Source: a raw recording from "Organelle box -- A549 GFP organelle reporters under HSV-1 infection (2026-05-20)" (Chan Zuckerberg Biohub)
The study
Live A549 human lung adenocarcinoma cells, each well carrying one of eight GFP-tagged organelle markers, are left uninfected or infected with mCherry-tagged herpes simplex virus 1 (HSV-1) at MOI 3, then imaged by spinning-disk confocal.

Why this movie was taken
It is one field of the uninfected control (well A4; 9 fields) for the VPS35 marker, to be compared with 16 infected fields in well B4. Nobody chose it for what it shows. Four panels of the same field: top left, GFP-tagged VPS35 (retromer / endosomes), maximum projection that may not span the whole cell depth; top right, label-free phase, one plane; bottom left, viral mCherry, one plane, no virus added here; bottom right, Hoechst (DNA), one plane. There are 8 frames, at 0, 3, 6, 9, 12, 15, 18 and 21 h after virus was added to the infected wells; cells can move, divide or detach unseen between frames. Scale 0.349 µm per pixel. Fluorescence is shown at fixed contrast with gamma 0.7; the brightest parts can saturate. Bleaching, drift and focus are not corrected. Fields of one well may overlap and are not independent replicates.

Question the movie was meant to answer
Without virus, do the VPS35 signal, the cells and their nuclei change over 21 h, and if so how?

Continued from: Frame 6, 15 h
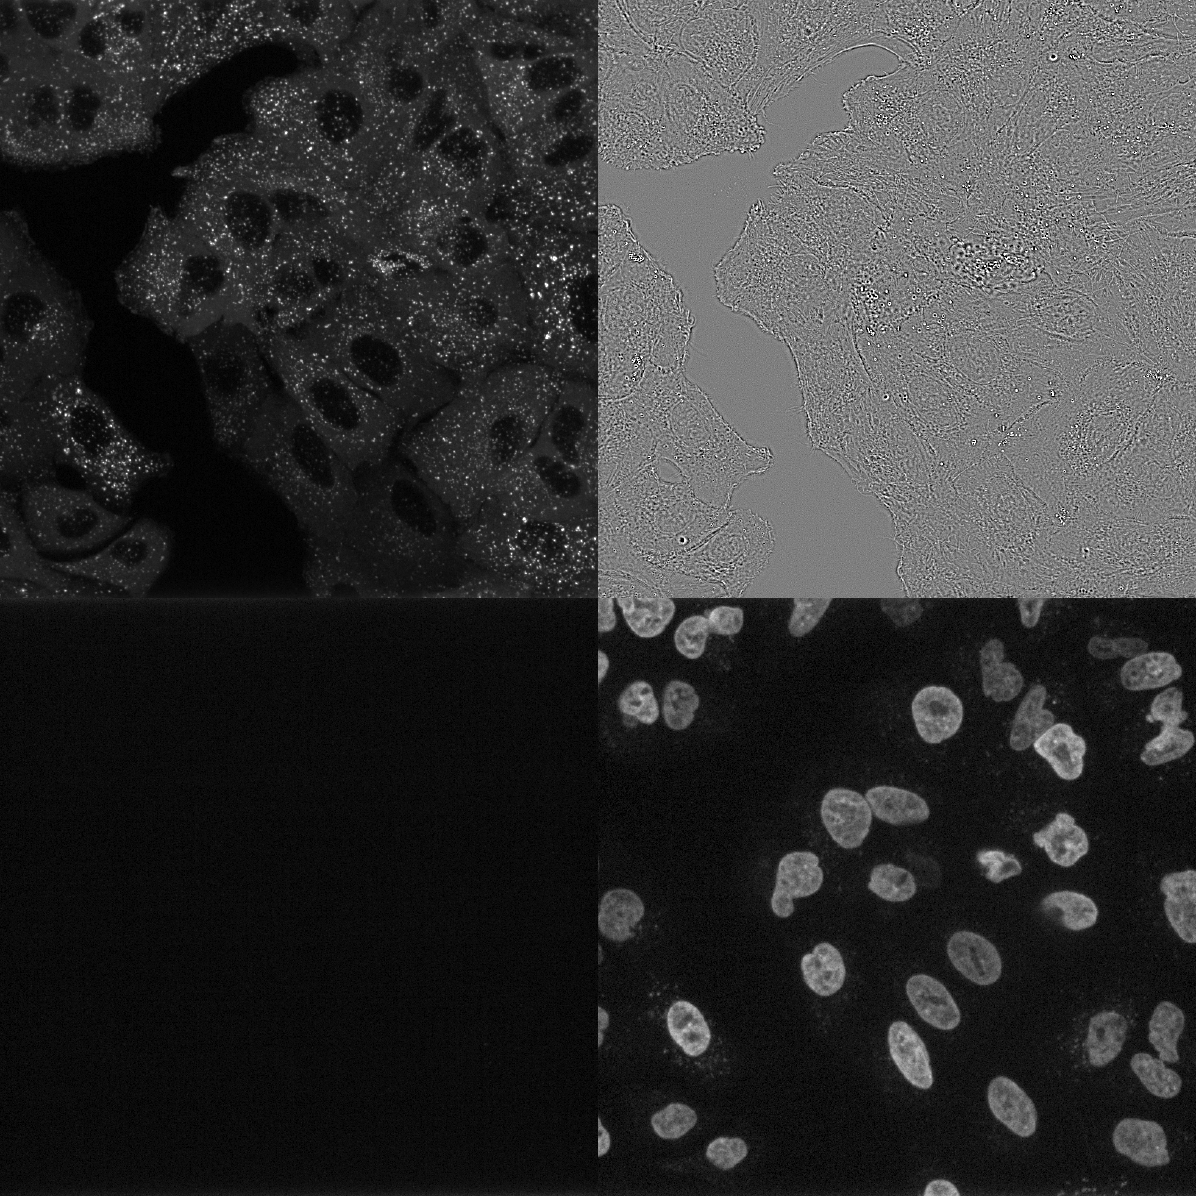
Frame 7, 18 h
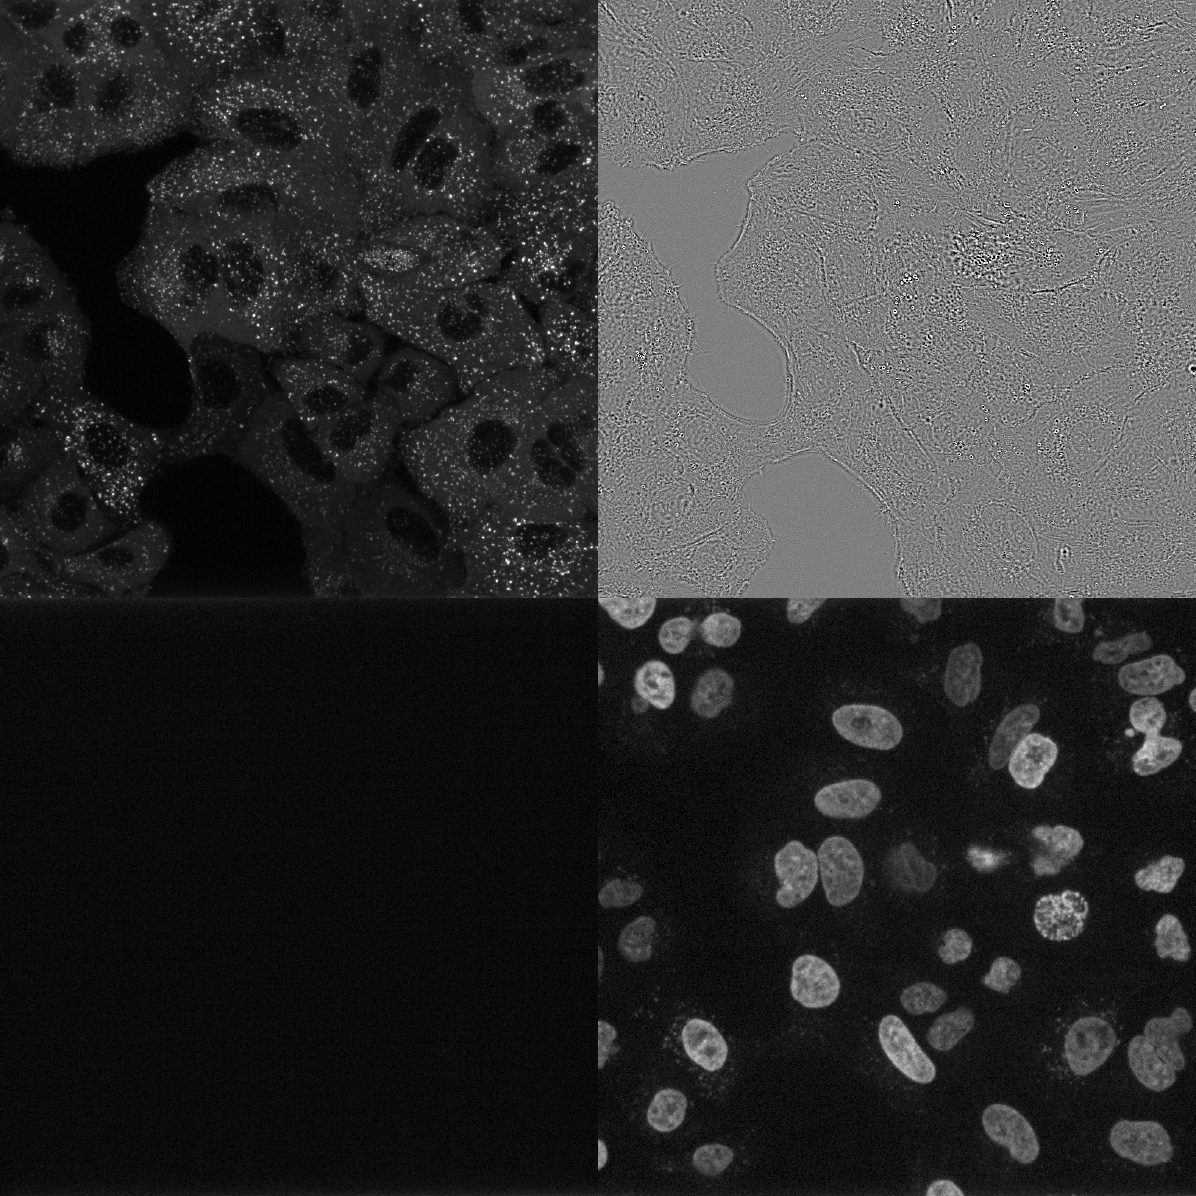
Proliferation continues in the uninfected sheet, with two neighbouring cells apparently dividing almost together. The two large oval nuclei in its centre at 15 h have been replaced by four smaller ones in two pairs. Their similar timing may mean the parents were sisters, though their lineage was not followed. All four nuclei exclude VPS35 and the cytoplasm around them is punctate, as in interphase cells.

Just above, a notched nucleus has become round, its chromatin condensed into bright threads and clumps. This looks like prophase: VPS35 remains excluded, suggesting its nuclear envelope is still a barrier, and puncta remain abundant in the cytoplasm.

Spreading cells have sealed the narrow channel to the upper-left island and joined the lower-left group, splitting the gap into two smooth-edged spaces. The vacuolated cell persists, its DNA compact and blurred within a cluster of VPS35. The lobed nucleus next to it is blurrier and no longer leaves a VPS35-free shadow, which it did at 15 h; its envelope may be failing, or the vacuolated cell may have slid over it. Elsewhere VPS35 stays punctate, and mCherry stays empty.

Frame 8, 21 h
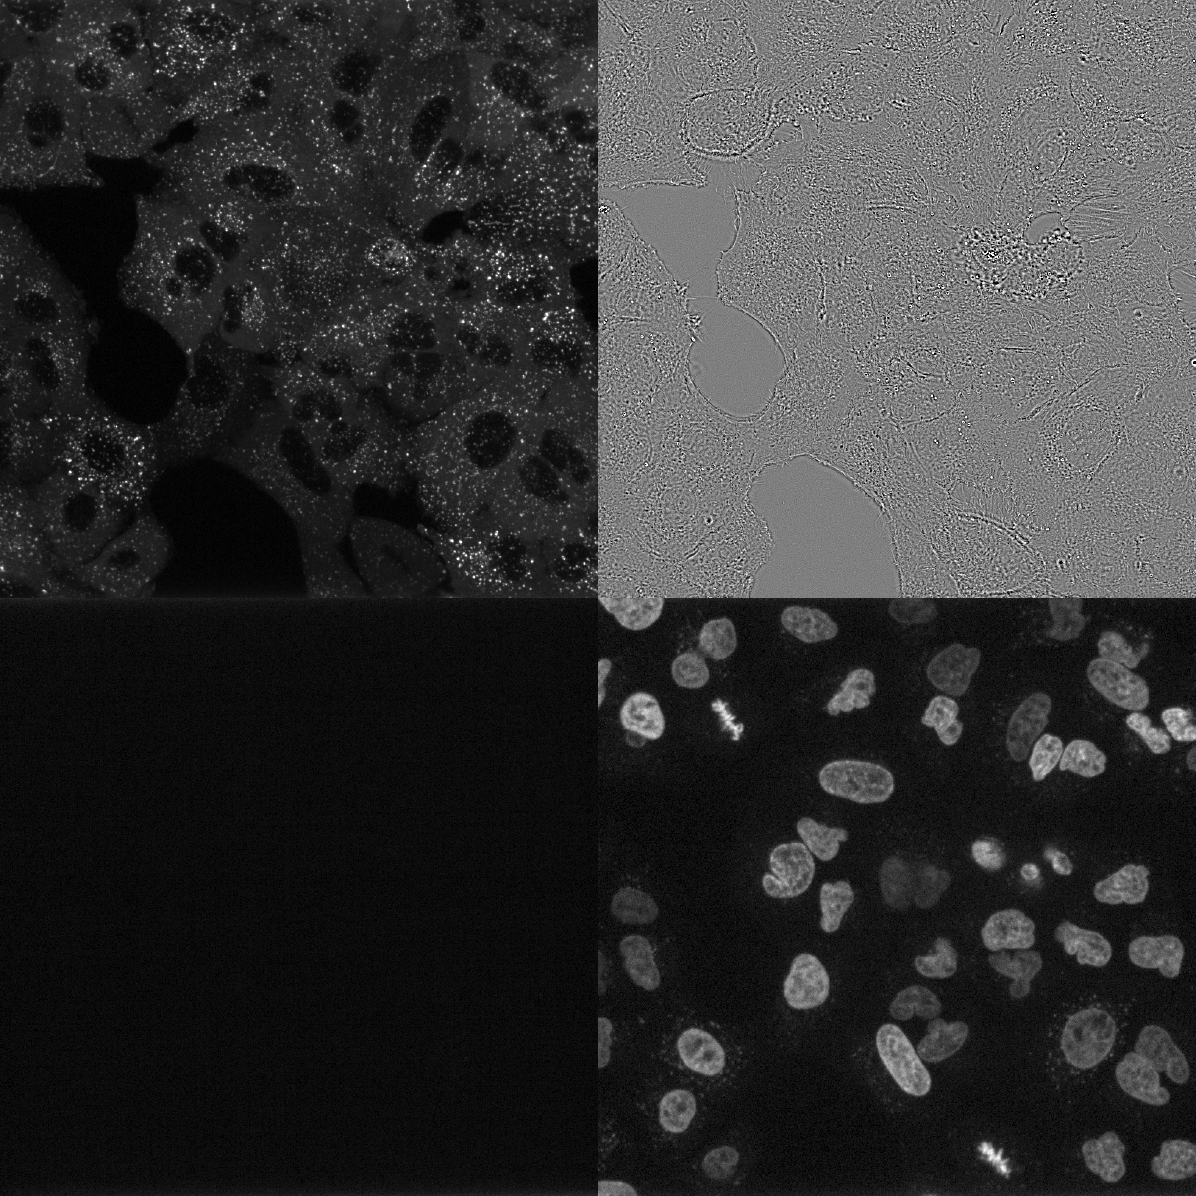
The uninfected sheet is still proliferating at 21 h. The prophase cell has probably completed mitosis: two lobed nuclei flank its former position. Several other single nuclei have given way to smaller, irregular pairs, consistent with division. Two more cells are in metaphase, one in the upper-left island and one near the lower margin, each with an edge-on plate and VPS35 haze filling the nuclear area except along the plate. The upper-left one seems to come from the pair born between 3 and 6 h, so its cycle took about 15-18 h, shorter than a reported A549 population doubling time of about 24 h (PMC7781920). The lower one has pulled back, opening a gap beside it. It had few bright VPS35 puncta before mitosis, so that sparse pattern need not mean endosomes dispersed.

The vacuolated area now reaches over its neighbour's position and borders a new hole of about 100 µm², with thin fibres stretched from neighbouring cells. Its own compact DNA still sits within the VPS35 cluster, but the lobed nucleus beside it is replaced by two bodies of only about 50 µm². The neighbour's nucleus may therefore have fragmented, as in cell death, though overlap could contribute.

Overall, without virus, cells divide, spread and occasionally deteriorate, while VPS35 puncta stay near 6 per 100 µm² of cell area. Any infection effect must exceed this baseline of crowding, mitosis and cell-to-cell variation. The mCherry channel stays empty.

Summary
In these uninfected A549 cells, VPS35 marks retromer, which from other work recycles cargo from endosomes. It appears as puncta over a cytosolic haze outside interphase nuclei throughout the movie. Cells spread and migrate from subconfluent islands, so the area they cover rises from about 60% to 83% of the field. The central gap shrinks from about 4,000 µm² at 0 h to 400 µm² at 9 h and is sealed by 12 h. By 18 h lamellae bridge the channel between islands, leaving two smooth-edged spaces.

Cells also proliferate. A nucleus with clumped chromatin at 3 h is replaced by two by 6 h; a metaphase at 12 h gives two nuclei at 15 h; two neighbouring nuclei become four by 18 h; a probable prophase nucleus at 18 h is replaced by a lobed pair at 21 h, when two more metaphases appear. By rough count, DNA bodies rise from the mid-thirties to about fifty, although migration and nuclear fragments contribute. In metaphase, VPS35 haze fills the former nuclear area except along the plate; exclusion returns in daughters. One vacuolated cell re-spreads by 6 h and then deteriorates; by 21 h a neighbouring lobed nucleus, rather than its own, has probably fragmented.

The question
VPS35 shows no field-wide switch in organisation. Puncta density stays at 5.7-6.4 per 100 µm² of cell area from 0 to 21 h, with persistent cell-to-cell variation, and two other fields of this well are similarly steady. The same count falls from 6.1 to 1.9 in one infected field, so it can register a change. The haze dims by about 17%, also seen in the other two uninfected fields, which may be bleaching, thinner spread cells or less protein. The cells change clearly, spreading, crowding and closing gaps. Nuclei become more numerous, and many are smaller, paired or lobed late on; mitotic chromatin is plain at 12, 18 and 21 h. Nuclear Hoechst falls by about 44%, again as in the other fields, so DNA brightness across time is not a safe measure of chromatin. The mCherry channel stays empty.

Three-hour gaps hide most divisions, a projection merges overlapping puncta, and one well cannot give replicates. It says nothing by itself about infection.

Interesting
1. The closely apposed nuclei in the central cell region at 0 h seem to be the pair that has separated by 3 h and becomes four by 18 h. They could be sisters keeping cell-cycle timing, or a binucleate cell; four nuclei in two separated pairs favour sisters. One nucleus of the upper-left pair born between 3 and 6 h reaches metaphase at 21 h while its neighbour does not, so apparent sisters are not always synchronous. Moderate confidence. Test: 10-minute imaging with membrane and FUCCI markers.

2. VPS35 puncta persist in metaphase. In the 12 h cell they number about 7 per 100 µm², against 9 in the cytoplasm beforehand and 7 in the daughters, with the very brightest fewer. The upper-left cell at 21 h falls from about 13 to 6, but only to 6 from 7 when the nuclear area is counted too; the lower one was sparse beforehand. Partial loss from endosomes is possible, but rounding could explain it. Low confidence. Test: follow the same cells in full z-stacks with a second endosome marker.

3. Hoechst puncta surround some nuclei, at lower right from 3 h and in a left-hand cell by 9 h, without obvious death by 21 h. They may be dye in lysosomes, cytoplasmic DNA or mitochondrial DNA. Moderate confidence that they are real, low about identity. Test: LysoTracker, anti-DNA and TOM20 staining, with Hoechst dose controls.

